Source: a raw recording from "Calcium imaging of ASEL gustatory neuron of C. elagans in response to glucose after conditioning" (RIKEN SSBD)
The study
Adult worms were fed overnight on NaCl-free plates with 100 mM glucose (conditioned) or without it (naive). Each was then held in a microfluidic device while glucose at the nose was stepped down and back up. The groups are naive wild type, conditioned wild type and conditioned unc-13(e51), a mutant defective in synaptic transmission.

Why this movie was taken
It is one of several recordings of the conditioned unc-13(e51) group. It shows the head of one adult with the FRET calcium indicator YC2.60 in ASEL. Three panels show the same field: CFP (left), YFP (middle, same grey scale) and YFP/CFP ratio (right; blue 1.7 or less, lower calcium, to red 3.8 or more, higher calcium; brightness follows total fluorescence). There are 241 frames, about 0.55 s apart, over about 132 s, at 0.4 µm per pixel. Glucose starts at 15 mM, drops to 0 mM at about frame 101 (55 s) and returns to 15 mM at about frame 201 (110 s); these switch frames are inferred from the protocol. Images are background-subtracted and smoothed, without motion, bleaching or bleed-through correction. Colour at dim edges or in autofluorescent tissue is not a calcium readout, and movement or focus can change brightness.

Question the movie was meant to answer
Does calcium in ASEL change when glucose is removed or returned in a conditioned animal with defective synaptic transmission, and if so, when and in which direction?

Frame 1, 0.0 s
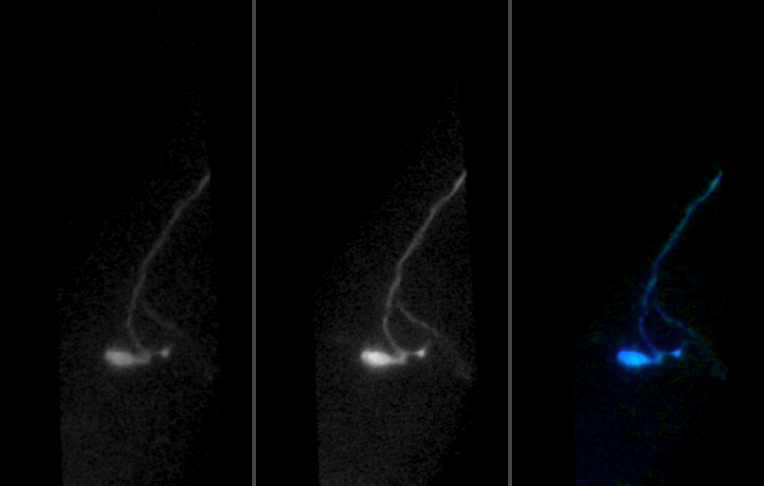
ASEL is a bipolar sensory neuron of the left amphid, and here it sits at low resting calcium under steady 15 mM glucose. Its brightly labelled cell body sends a long, thin dendrite forward toward the nose, where its sensory cilium would meet the fluid. A short process with a bright swelling leaves the same end of the soma as the dendrite, and a fainter fibre meets or crosses the dendrite a little farther forward; these are probably parts of the axon on its way to and within the nerve ring.

In other work, NaCl increases admit calcium through cGMP-gated TAX-2/TAX-4 channels at the ASEL cilium, and the depolarization then opens EGL-19 voltage-gated calcium channels [PMC6401061]. YC2.60 reports calcium because binding brings its CFP and YFP closer, raising YFP/CFP. UNC-13 primes synaptic vesicles, and ASE responses to NaCl are reported to survive its loss [PMC6401061]. In this conditioned mutant a glucose response would therefore point to ASEL itself, although gap junctions or neuropeptides could still contribute.

The ratio is near the low end of the scale in soma and dendrite, with no hot spot. The slightly higher values in the thin processes are less reliable because their signal is weak. The drop to 0 mM, due at about 55 s, will test whether this baseline shifts.

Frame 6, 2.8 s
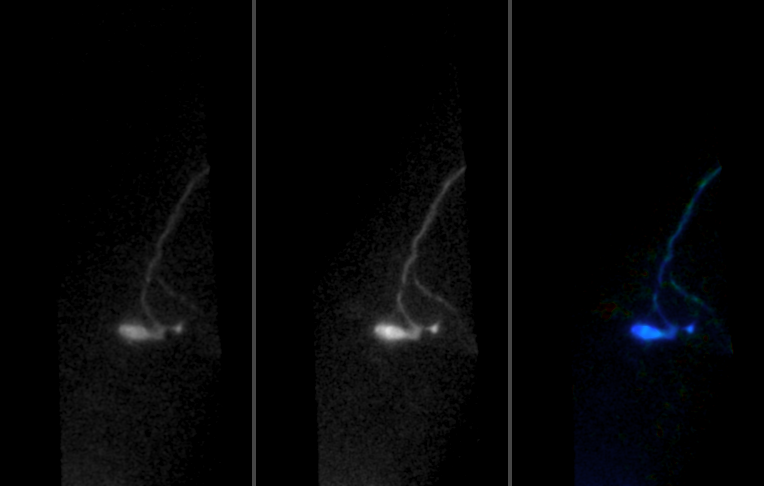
ASEL stays at low calcium under steady 15 mM glucose, and its ratio settles slightly further. The soma and the nearby swelling shift together toward the low end of the scale, a little unevenly, with no transient and no sign of a wave along the dendrite. The drop is small and long precedes the glucose step, so it is not a response to sugar removal. It could be calcium relaxing after the worm was handled or first illuminated, or simply faster bleaching of YFP than CFP; the ratio alone cannot separate these.

The head tissue also moves: mainly after about 1 s, the soma slides toward the nose with its processes, and the dendrite follows as it bends. Loss of UNC-13 severely weakens neuromuscular transmission, so this is probably weak residual muscle activity or passive slippage in the device. The accompanying dimming and patchy values along the thin dendrite are therefore poor evidence for local calcium changes.

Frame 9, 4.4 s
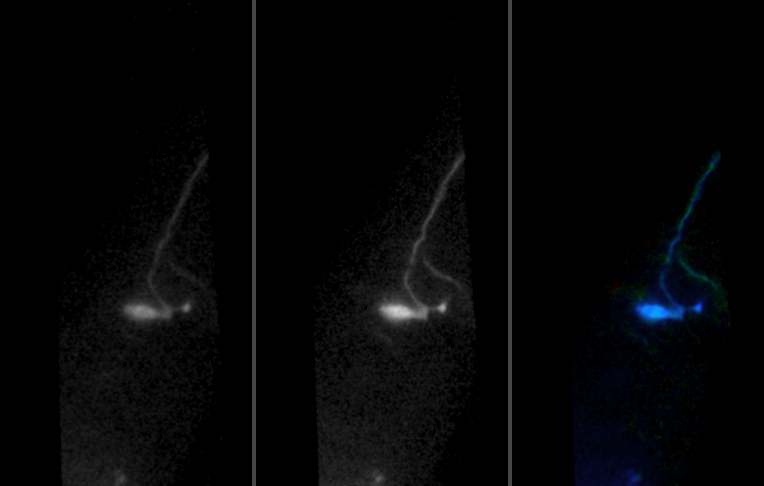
ASEL stays near the low-calcium end under steady 15 mM glucose, but its ratio creeps back up a little. The soma rises only slightly, hardly beyond its frame-to-frame flicker, and the swelling does not follow it; there is no peak and no wave arriving from the dendrite, so this looks like a small baseline fluctuation rather than a sensory response. The partial reversal weakens bleaching as the whole explanation for the earlier fall, since bleaching would not reverse. The soma blurs briefly at 3.9 s, so movement or focus could account for part of the change. A slight calcium rise is possible, but still well before the glucose step.

The head keeps sliding toward the nose, fastest at first and then slower, and carries the soma and processes together as the upper dendrite straightens. This remains compatible with weak muscle activity or passive slippage. The same advance brings a spot behind the soma into view, probably autofluorescent tissue rather than newly active cells.

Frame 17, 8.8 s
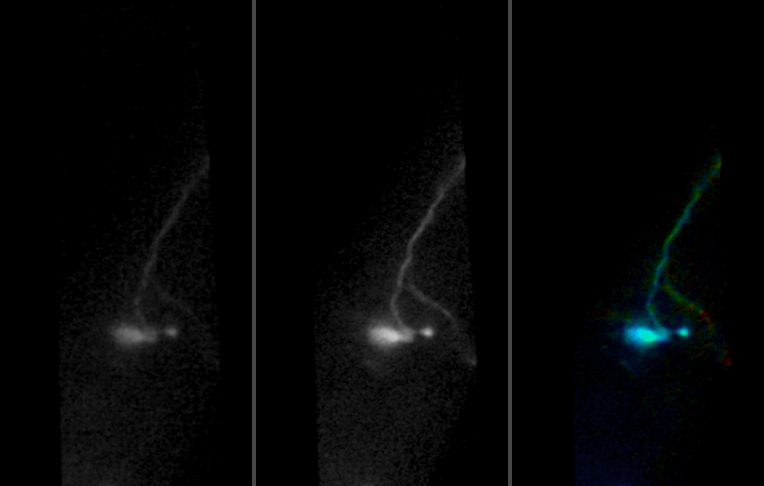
ASEL's calcium now rises clearly under steady 15 mM glucose, some 46 s before the sugar is due to drop. The soma ratio climbs over several seconds to the lower-middle of the scale, slowing toward the end. CFP dims while YFP holds up through about 7 s, the opposite shifts expected when YC2.60 binds calcium. The swelling lags and catches up by 8.2 s. The dendrite also rises, but its weak signal cannot show where the rise began. The creep I called a small fluctuation at 4.4 s now looks like the start of this larger rise.

Because UNC-13-dependent transmission is impaired, this probably reflects ASEL's own channels opening, though gap junctions, neuropeptides or a response to light or mechanical stress remain possible.

The head's forward slide stalls, then reverses after 7.2 s, carrying soma and processes back. The rise begins before this reversal, so retraction cannot explain its onset, although blur at 6.0 and 8.8 s makes those individual values less certain.

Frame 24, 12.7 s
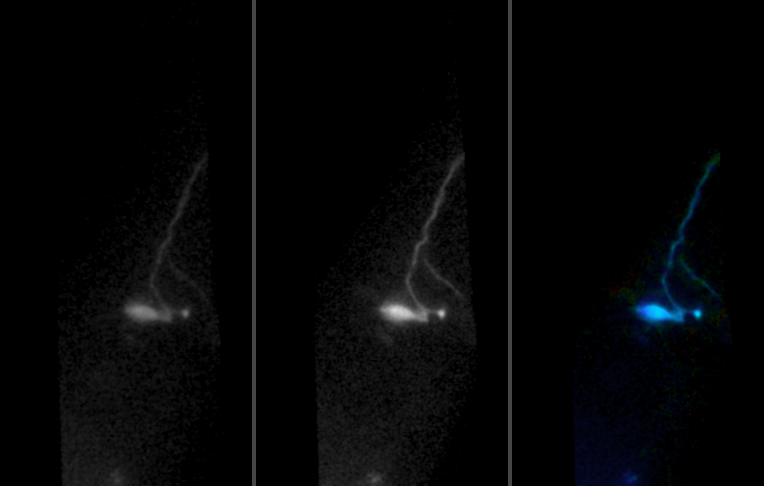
ASEL's calcium rise proves to be a transient: it tops out around 8 s, stays high until about 9.4 s and then subsides over about 3 s, all under steady 15 mM glucose. The soma ratio falls from the lower-middle of the scale to nearer its low end by about 12 s. The swelling and dendrite follow, and CFP recovers along the dendrite without a matching gain in YFP, as expected if YC2.60 is releasing calcium. Channels probably close while pumps and exchangers clear the calcium. The indicator's high affinity may make the decay look slower than it is.

The head slides toward the nose again, carrying the soma and bringing the spot behind it back into view, while the lower dendrite bends. Ratio was also low during the earlier forward slide and high around the reversal, so a mechanical or focus contribution remains possible. Either way, ASEL's baseline fluctuates by itself in this mutant, and a change at the glucose step must be judged against swings of this size.

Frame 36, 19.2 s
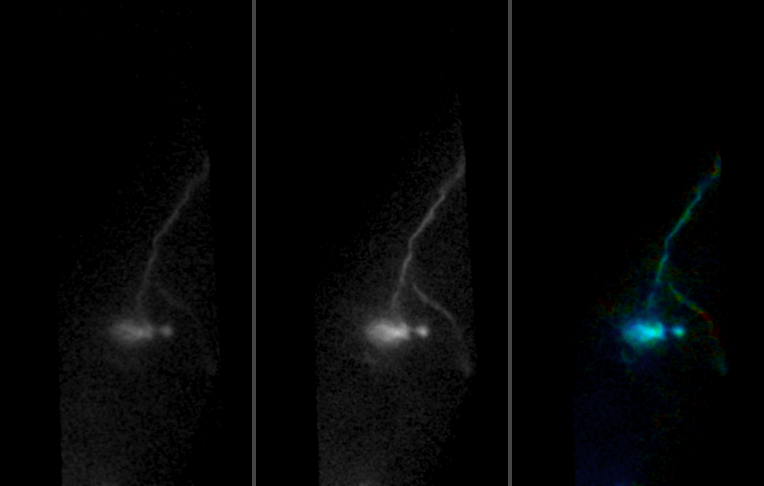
ASEL begins a second spontaneous calcium rise, still under steady 15 mM glucose and about 36 s before the sugar should drop. After the first transient, the soma rests at low ratio until about 17 s with only small flicker, then climbs within about 1 s to the lower-middle of the scale. The climb is about as steep as the fastest part of the first rise but ends slightly lower. The soma brightens unevenly, and the swelling is clearly higher by 19.2 s. Probably ASEL's voltage-gated calcium channels have reopened; the thin dendrite is too dim to show whether the signal arrived from the cilium.

The head then retracts abruptly, pulling the soma away from the nose and straightening the lower dendrite. Most of the rise is already present at 18.2 s, when the soma has barely moved, so retraction is unlikely to cause its onset, although blur makes the 19.2 s value less certain. Both rises precede a retraction, so calcium and movement may be linked, through shared activity or mechanical strain, but two episodes cannot establish this.

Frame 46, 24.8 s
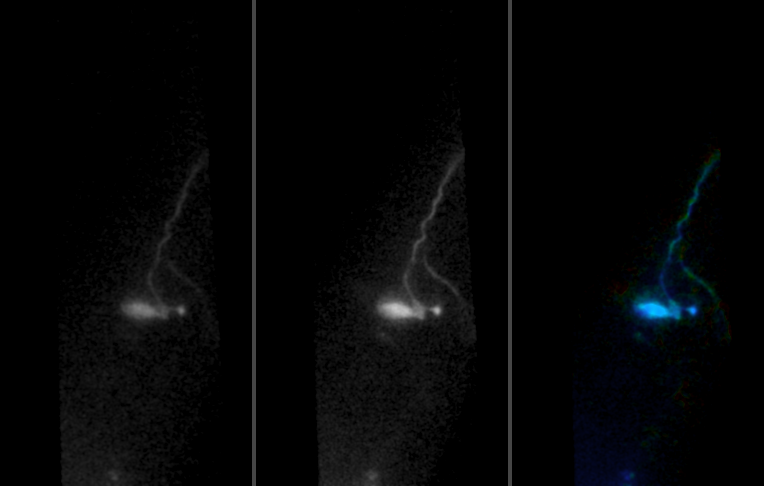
ASEL's second calcium transient is over almost as soon as it rises, and the cell returns to low calcium while glucose is still 15 mM. The soma ratio falls fastest from 19.2 to about 22 s, then stays near the low end; the slight lift at 24.8 s is within flicker. The swelling falls along with the soma, and the lower dendrite also ends lower. Voltage-gated channels have probably closed, leaving pumps and exchangers to clear the calcium.

The soma barely moves toward the nose until about 21 s, when much of the fall has already occurred; the head then slides forward, bowing the lower dendrite. The slide therefore cannot have started the decline, although the soma also sharpens as the ratio falls, so blur may have exaggerated the 19.2 s peak. Low ratio again accompanies a forward position, keeping a link between movement and calcium plausible. Two brief rises that both reverse also argue against steady bleaching as their cause.

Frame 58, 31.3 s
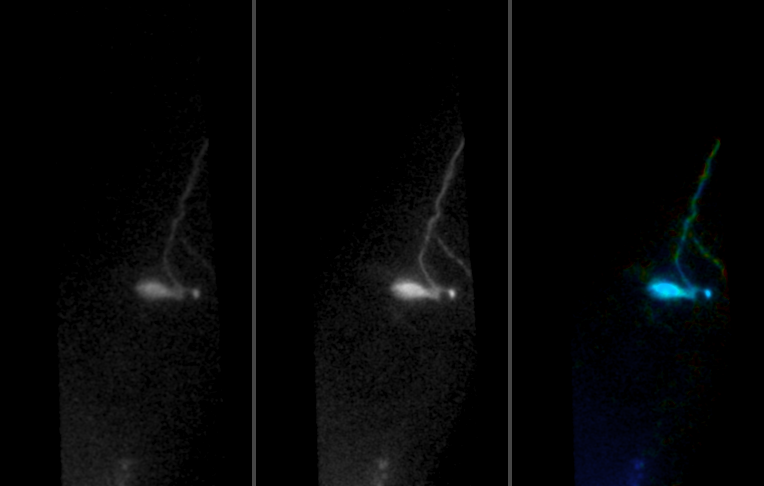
ASEL starts a third spontaneous calcium rise, still under steady 15 mM glucose and about 24 s before the sugar should drop. The soma ratio stays near its low end until about 28 s, lifts slightly by 29.1 s, then climbs mostly by 30.2 s to the lower-middle of the scale and holds there. The swelling lags by about a second, and the lower dendrite rises too. YFP in the soma brightens more than CFP, as expected if YC2.60 is binding calcium rather than just coming into focus. Voltage-gated channels have probably reopened. The three rises begin roughly 11 to 13 s apart, hinting at slow intrinsic excitability, though three events cannot establish a rhythm.

The head slides toward the nose, pauses around 28 s, then advances through the rise. High ratio now accompanies forward motion, which weakens my earlier association of low calcium with a forward position and makes a simple position artefact less likely.

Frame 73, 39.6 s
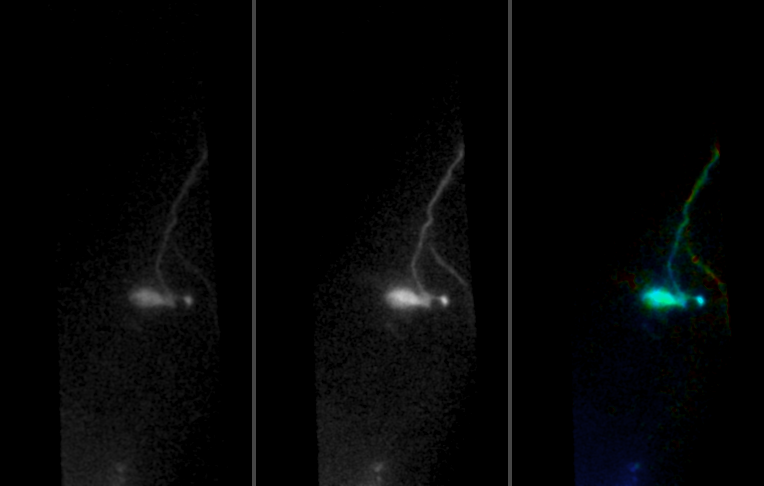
ASEL's third spontaneous calcium rise becomes its largest and longest so far, still under steady 15 mM glucose. The plateau at 31.3 s was only a pause: the soma ratio climbs again, fastest until about 34 s, and peaks somewhat below mid-scale (about 2.5) around 35 to 37 s. It then falls partway by 39.6 s, staying above its 31.3 s level. CFP in the soma dims while YFP is largely maintained, as expected when YC2.60 binds calcium. The swelling and lower dendrite rise and ease back too, without showing where the signal began. Channel opening probably outpaced clearance for several seconds, perhaps with release from internal stores, before pumps and exchangers began to catch up.

The head stops advancing and drifts slowly away from the nose, mostly after the ratio has climbed. A third rise followed by retraction strengthens the association, but not a cause. With calcium still elevated about 15 s before the glucose step, this unstable baseline could mask or mimic a response.

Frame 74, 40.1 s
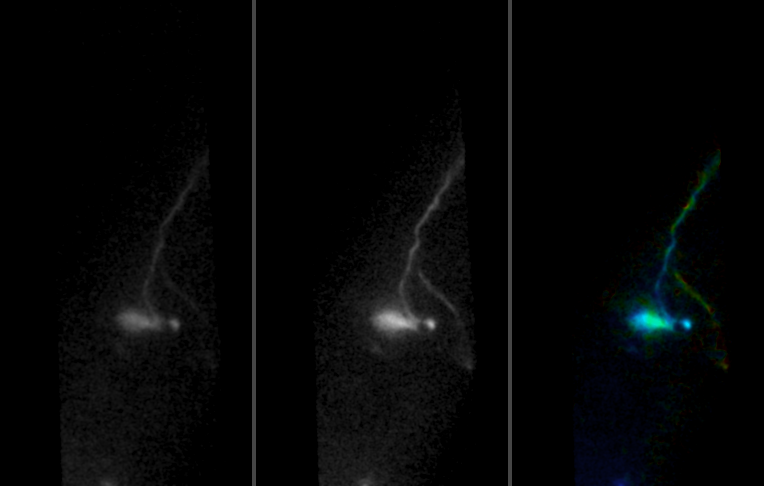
The head of this mutant retracts abruptly while ASEL's third calcium transient is probably still subsiding, about 15 s before the glucose drop. In one frame interval, the slow backward drift becomes a jerk that carries the soma, swelling and dendrite together away from the nose by about half a soma length. This probably reflects a residual body-wall muscle contraction or a sudden slip in the device.

ASEL's ratio edges lower in the swelling and in one side of the soma, while the soma's centre stays near its previous level. That fits calcium continuing to be pumped out, but the soma also blurs and dims in both channels, so the uneven pattern is not good evidence for separate calcium domains. The ratio was already falling before the jerk, so the jerk did not start the decline. An abrupt retraction again comes after a rise, as it did after the second, but here it lags the peak by several seconds, which argues against a tight coupling.

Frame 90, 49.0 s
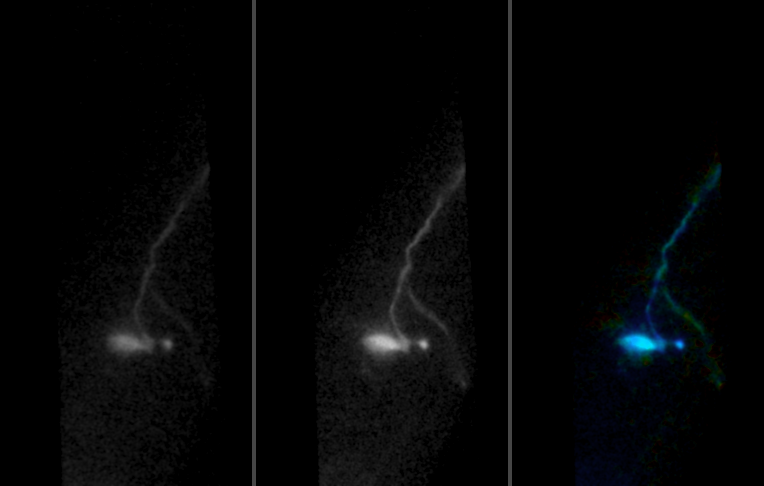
ASEL's third spontaneous calcium transient finally ends, returning the cell to low calcium under steady 15 mM glucose. The decline I expected to continue at 40.1 s instead stalls: the soma holds an intermediate ratio until about 43 s, then falls sharply by 44.6 s and reaches its low end by about 46 to 47 s. The swelling and dendrite fall too. CFP in the soma recovers by 44.6 s, as expected when YC2.60 releases calcium. Some channels probably stayed open, balancing clearance, until they closed and pumps and exchangers prevailed.

The soma barely moves during the steep fall, so movement is unlikely to explain it. The head then drifts away from the nose, fastest near the end.

By 49.0 s, the soma and lower dendrite lift slightly, with little change in the swelling. This may be a fourth rise or a focus effect of the retraction. If it is a rise, it precedes glucose removal by about 6 s and could carry over into the step.

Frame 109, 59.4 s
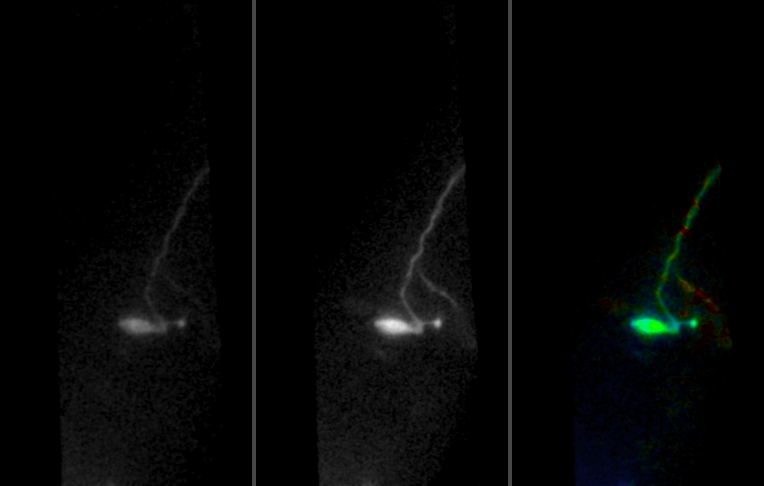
ASEL's calcium climbs steeply just after glucose should have dropped to 0 mM, giving the first candidate response to sugar removal. The slight lift at 49.0 s reverses by 50.6 s, so it was not a fourth rise, and the soma and swelling are near the low end across the inferred switch at 55 s. The soma edges up by 56.1 to 57.8 s, then jumps close to mid-scale by 59.4 s, with the swelling and dendrite rising too. CFP in the soma dims while YFP brightens, as expected when YC2.60 binds calcium.

Probably glucose removal depolarizes ASEL and opens its voltage-gated calcium channels; with UNC-13 impaired, that would favour a response arising in ASEL. The climb is steeper than any spontaneous rise and is already slightly higher than the third. In three other recordings of this group ASEL also climbs steeply, at about 54 to 56 s, which supports a response, although here it comes about 3 s later and coincidence in one animal remains possible.

The head slides toward the nose as calcium rises, but the opposite CFP and YFP changes argue against movement or focus alone.

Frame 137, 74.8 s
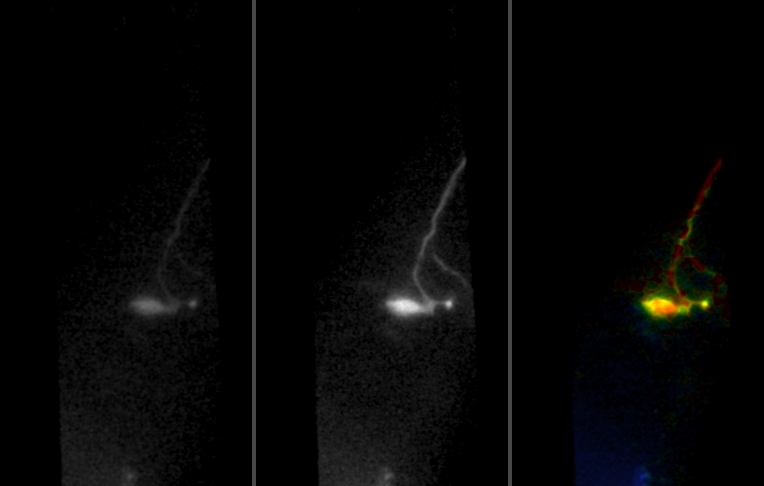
ASEL's calcium surges to its highest level so far, about 20 s after glucose should have dropped, after wavering first. The rise at 59.4 s continues to just above mid-scale by about 62 s, then falls to the lower part of the scale by 67.1 s. The soma returns to about mid-scale by 69.8 s, dips slightly, and jumps to the upper part of the scale, mostly between 73.7 and 74.8 s. The swelling and dendrite rise with it. CFP dims in soma and dendrite while YFP largely holds, as expected when YC2.60 binds calcium.

The first rise already exceeded the third spontaneous one (soma ratio about 2.8 against 2.5), but it reversed, so alone it was modest evidence for a response. A second rise of the same size and then a far larger surge strengthen the case. Glucose removal may be raising ASEL's excitability, so that voltage-gated channels open in larger bursts; the delay of the surge itself leaves some room for spontaneous activity.

The head slides toward the nose, mainly during the last rise, but the CFP loss without matching YFP loss argues against movement alone.

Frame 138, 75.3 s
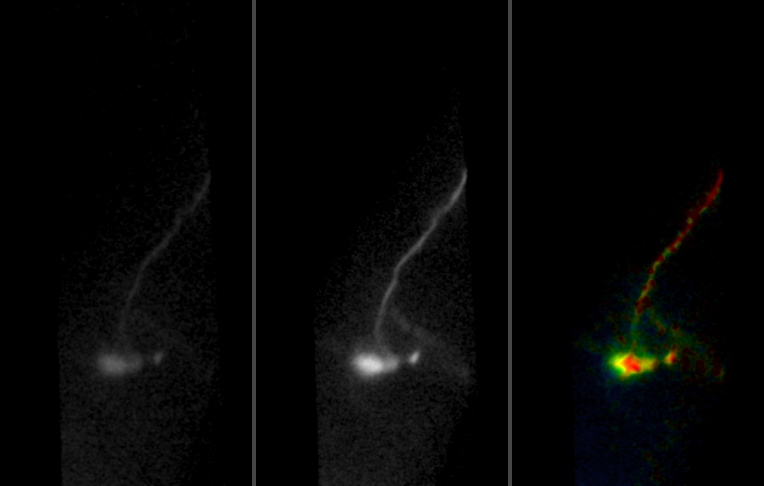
The head of this mutant retracts abruptly while ASEL's calcium is at or near the top of its surge, about 20 s after glucose should have dropped. In one frame interval the soma and swelling jump about 27 µm away from the nose, roughly one and a half soma lengths and nearly three times as far as at 40.1 s, pulling out the bend in the lower dendrite. Residual body-wall muscle contraction is the likeliest cause, though a slip in the device is possible.

The centre of the soma and the swelling reach a still higher ratio, so channel opening probably still matches or outpaces clearance. However, both structures blur and share a lopsided pattern, higher on the same side, which suggests motion between the channels rather than calcium domains; the extra increase is uncertain.

The surge was established before the jerk, so the jerk did not start it. Another retraction after a rise strengthens the association between calcium and movement, but with UNC-13 impaired, ASEL driving muscle through ordinary synapses is doubtful.

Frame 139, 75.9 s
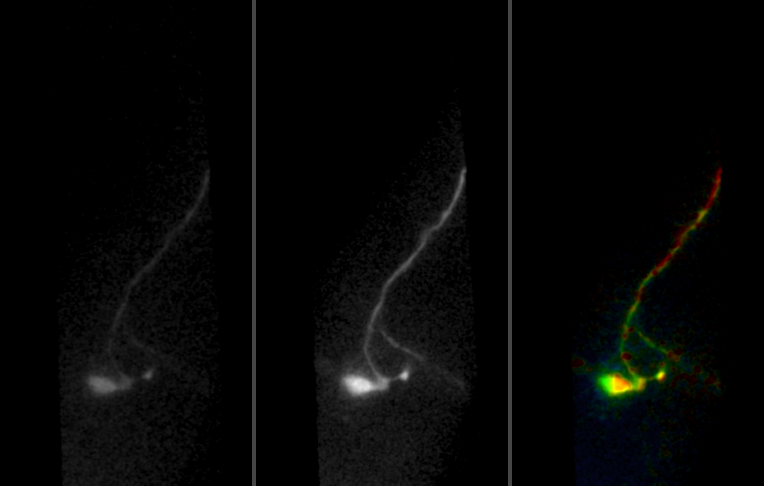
ASEL's calcium stays high about 21 s after glucose should have dropped, but the extra increase seen during the jerk does not last. As the soma and swelling come back into focus, their ratios ease down together, the soma's centre still in the upper part of the scale. This supports the view that the 75.3 s maximum was partly blur, although pumps and exchangers may be starting to outpace calcium entry. One frame cannot separate these, but the surge itself survives the sharper view, so it is not just an artefact of the jerk.

The soma's lopsided ratio persists, lower at its outer edge. With the head still moving, that probably reflects imperfect overlap of CFP and YFP rather than a calcium domain.

The retraction continues for another half soma length or so, carrying soma and swelling together, so the muscle contraction or slip outlasts one frame interval. The dendrite's base and the fainter crossing fibre become clearer, suggesting that the tissue also tilts or shifts in depth.

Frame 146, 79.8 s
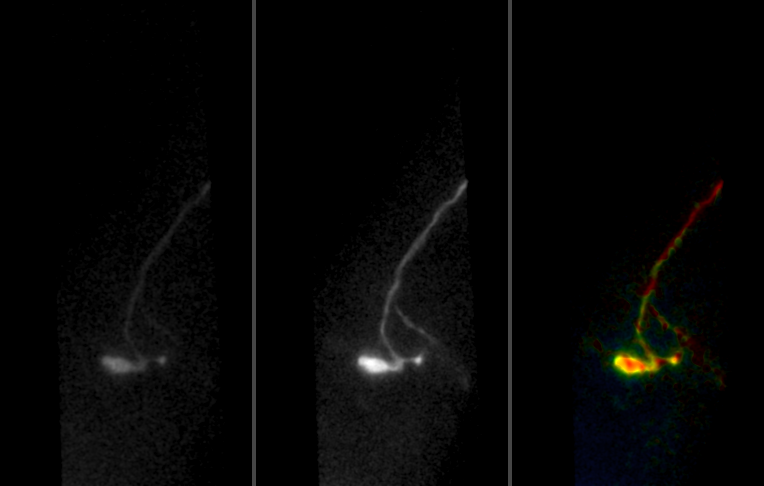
ASEL's calcium is high again by 79.8 s, about 25 s after glucose should have dropped, after a brief, shallow dip in the surge. The ratio in soma and swelling eases to about two-thirds of the way up the scale by 76.5 s (about 3.1) and stays there at 77.0 s, returns to the upper part of the scale by 78.1 s, then climbs further. By 79.8 s YFP in the soma is brighter than at 75.9 s with little CFP gain, as expected when YC2.60 binds calcium.

The dip continues the decline seen at 75.9 s and persists at 76.5 and 77.0 s, when the head is almost still, so at least part of it is probably real; motion may also have raised the values during the jerk. Even its lowest point lies above the earlier peaks at 62 and 70 s. The recovery suggests that voltage-gated channels remain active or reopened. Such prolonged high calcium strengthens the case that glucose removal excites ASEL, though the late onset of the surge remains a weakness.

The head then slides toward the nose by about half a soma length, so this rise accompanies forward motion.

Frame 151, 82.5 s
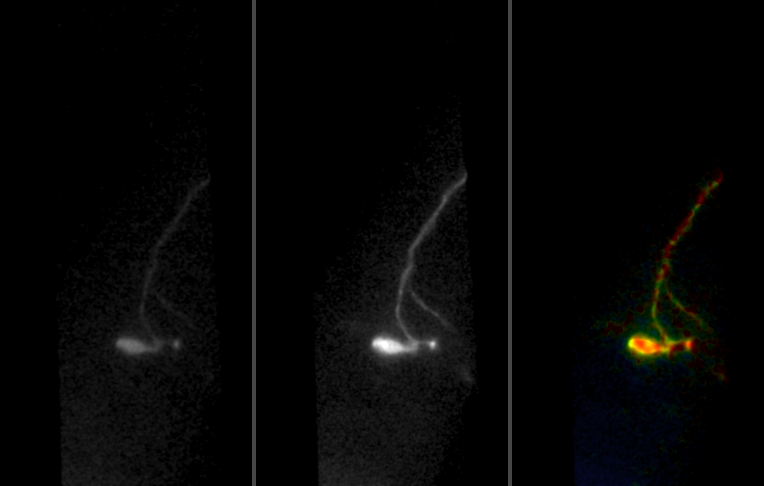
ASEL holds its calcium high through about 27 s after glucose should have dropped, so the surge has become a plateau. The soma's centre stays in the upper part of the scale and the swelling remains high. Small frame-to-frame changes, including a slightly higher centre at 82.0 s, are within flicker. Calcium entry, probably through voltage-gated channels, now roughly balances pumping and exchange. YC2.60's high affinity could also flatten the top, hiding further increases.

No spontaneous rise before the switch reached this level, let alone held it for several seconds, which strengthens the case for an excitatory effect of glucose removal in ASEL. The third one did last well over 10 s at lower ratios, however, so duration alone is not decisive.

The head keeps sliding steadily toward the nose, carrying the soma about half its length as the dendrite bends. The ratio stays level throughout, so position alone does not set it.

